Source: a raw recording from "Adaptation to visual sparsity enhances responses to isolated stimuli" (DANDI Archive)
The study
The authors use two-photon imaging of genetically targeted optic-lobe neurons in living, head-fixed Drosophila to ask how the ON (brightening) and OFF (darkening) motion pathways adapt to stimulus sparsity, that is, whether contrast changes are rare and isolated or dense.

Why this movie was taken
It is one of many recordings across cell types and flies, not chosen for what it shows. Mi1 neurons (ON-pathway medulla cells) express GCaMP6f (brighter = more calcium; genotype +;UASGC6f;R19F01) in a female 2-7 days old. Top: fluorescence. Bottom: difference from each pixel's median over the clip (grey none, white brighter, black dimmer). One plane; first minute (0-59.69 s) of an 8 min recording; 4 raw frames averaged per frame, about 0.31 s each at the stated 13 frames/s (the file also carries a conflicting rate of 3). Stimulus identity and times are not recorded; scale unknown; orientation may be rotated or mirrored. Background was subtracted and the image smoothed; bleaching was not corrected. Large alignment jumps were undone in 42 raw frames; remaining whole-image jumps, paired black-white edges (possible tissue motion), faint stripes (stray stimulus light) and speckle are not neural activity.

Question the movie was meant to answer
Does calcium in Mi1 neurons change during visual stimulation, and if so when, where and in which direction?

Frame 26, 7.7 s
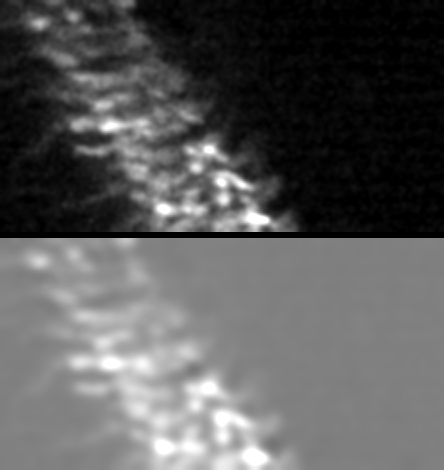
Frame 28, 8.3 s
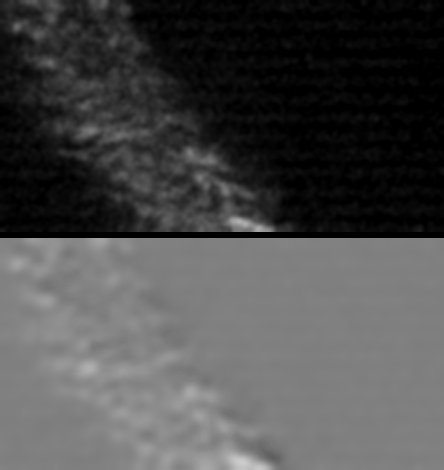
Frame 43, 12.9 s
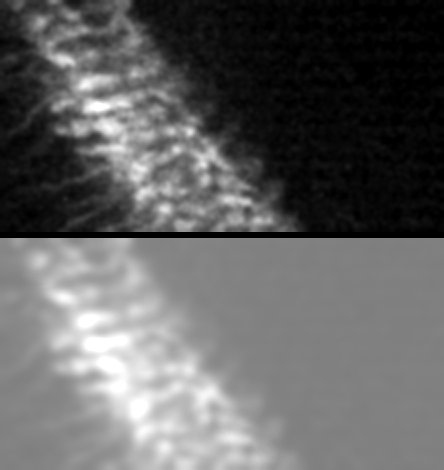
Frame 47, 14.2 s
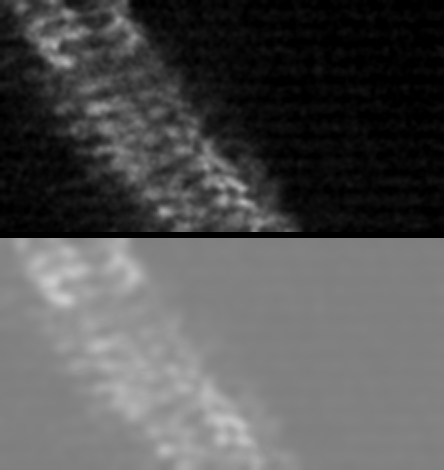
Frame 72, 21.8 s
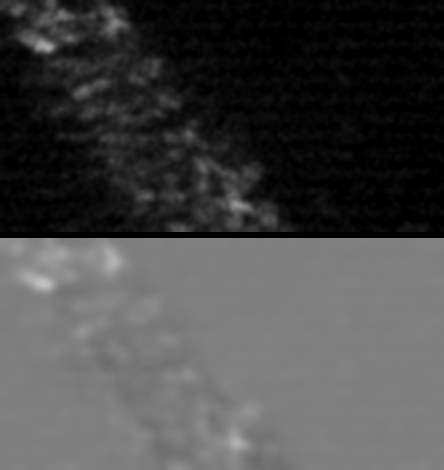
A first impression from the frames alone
Sweeps may come in alternating strong and weak pairs, a hidden cycle of about 24.4 s on top of the 12 s cycle. Seen in frames: three features of the nine sweeps seem to change together. (1) Size: the pairs near 7.6/12.9 s and 32.0/37.3 s, and the sweep at 56.5 s, are strong, with the lower cluster of varicosities at or near display saturation except at 12.9 s. The pairs near 20.0/25.3 s and 44.5/49.8 s are weaker and more even along the band. (2) Timing: the gap inside each pair is about 5.3 s every time, but the gap to the next pair alternates at about 7.1, 6.7, 7.2 and 6.7 s, so the weak pairs come about 0.2 s late. (3) Transit: the strong downward sweeps take about one frame from upper to lower end (7.4-7.7, 31.7-32.0, 56.3-56.6 s), while the weak ones take about two (19.7-20.3, 44.0-44.6 s). Calcium level just before a sweep does not explain this: 49.8 s is modest from a low start and 12.9 s is large from a raised one. Inference: two kinds of pass may alternate, for example bright and dark bars. Established knowledge: Mi1 is an ON cell, so a dark bar would drive it mainly at its trailing edge, which arrives later and could evoke a different response size. Two contrasts, widths or tilts would also fit. Caution: the 0.2 s lag is less than one 0.31 s frame, there are only nine sweeps, and the pattern was found after looking.

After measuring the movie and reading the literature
Alternating strong and weak sweeps follow the stimulus
In two flies filmed on the same clock, waves of calcium crossing these light-sensitive cells come as two strong passes then two weaker passes about 0.2 s late, every 24.4 s (a third fly agrees only partly), which points to two kinds of moving stimulus, possibly bright and dark bars, and not to a rhythm of the brain.

What could not be tested comes first: there is no stimulus log and no full-rate or full-length recording, so the cause is inferred.

Mi1 cells tile the medulla as a map of the visual field, so a bar crossing the screen should run along the band as a wave of calcium. Successive sweeps do run in opposite directions, 27 of 27 in three Mi1 flies. This back-and-forth gives the 12.2 s cycle; unequal gaps are expected from where the imaged columns look (inference).

The longer cycle is real in the main movie and one other fly. Two strong passes are followed by two weaker and later ones every 24.4 s. Weak sweeps are about 0.6 times as large and 0.17 and 0.24 s late. Against same-direction neighbours, 10 of 10 sweeps in these two flies go the predicted way in both size and timing, by four timing measures. Simulated even sweeps in the same sampling give no such lag (0.000 +/- 0.026 s, maximum 0.074). If weak sweeps simply rise more slowly, the lag is usually small, though one of 200 runs reached 0.197 s.

The third fly is only partly in agreement. Its size differences have the predicted sign in 5 of 5 sweeps, but three are tiny; its timing agrees in 3 of 5. It fits the shared clock (26.46 s against 26.9 s expected), with a half-cycle alternative not far behind (r=0.44 v 0.35). Movies without these sweeps lack the period.

Two of the first reader's features fail. The slower crossing of weak sweeps reverses in the second fly, and weak sweeps are not more even along the band.

Since two flies share the clock at zero offset, the cycle belongs to the stimulus schedule. The best reading is a loop of light and dark bars: an ON cell answers a light bar at its front and a dark bar mainly at its rear, hence later in either direction. The record states that light and dark patterns were used and that early neurons respond positively to both when sparse. Against it, no dip precedes the weak response, and activity after strong passes is higher than after weak ones in all three flies, so background or history may contribute. I put light/dark bars at 68% and some two stimulus types at 88%.

The observation is thus partly right and the suggested cause plausible but unproven. It is probably the stimulus schedule plus a response the source abstract already announces. The full paper could not be found, so whether it plots this delay is unknown.

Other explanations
(a) Two contrasts of one polarity, about 10%: weaker and slower responses fit; a 0.17-0.24 s delay seems long (inference). Not excluded.
(b) Two widths, tilts or textures, about 10%: not excluded; needs the log.
(c) Background or adaptation history before each pass, about 8%: I correct my first draft, which said that gap activity does not alternate. Mean activity is higher after strong than weak sweeps in all three flies (1.35 v 0.89, 1.27 v 0.81, 1.00 v 0.85), though in two flies this is mixed with the large early activity at 8-20 s. Flies share the schedule, so repeats do not remove it.
(d) Rhythm arising in the cells, about 2%: two flies share zero offset, r=0.63.
(e) Sampling, motion, saturation or chance, about 2%: for size and delay see nulls. Relabelling in the two flies not used to find it: size 2/60 and 2/60; lag 2/60 and 11/60. Sampling plausibly explains the claimed transit difference.

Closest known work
Nearest: the source abstract (record, opened): same cells and preparation, positive responses to sparse light and dark. Differs: no cycle, size ratio or delay stated.
PMC13211874 (opened, passages): GCaMP6f in Mi1 with full-field flashes, transient rise at light onset then plateau; moving bars in T4/T5. Differs: no light/dark bar timing in Mi1 in the passages seen.
PMC8371135 (opened, passages): ON and OFF flickering bars on Tm cells; Tm2 and Tm9 rise to dark and fall to bright bars. Differs: OFF-pathway cells, no sweeps.
PMC6917495 (opened, no match to trailing edge/bright bar/rebound): T5 recordings.
PMC6123681 (not opened, search opening only): light/dark timing of moving bars in humans and cats.
Left as new: only the ratio and delay in these flies, of unknown cause.

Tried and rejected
Transit difference: reversed in the second fly. Evenness: not supported. Dark-bar dip: absent as a class difference. Post-sweep undershoot: confounded with background and drift, not claimed. Full repeat in the third fly: withdrawn after the bracketed test. 'Gap activity does not alternate': withdrawn. Centroid timing first failed on the second fly and was replaced by half-rise per bin. Ten literature searches found neither the source paper nor a matching Mi1 measurement.

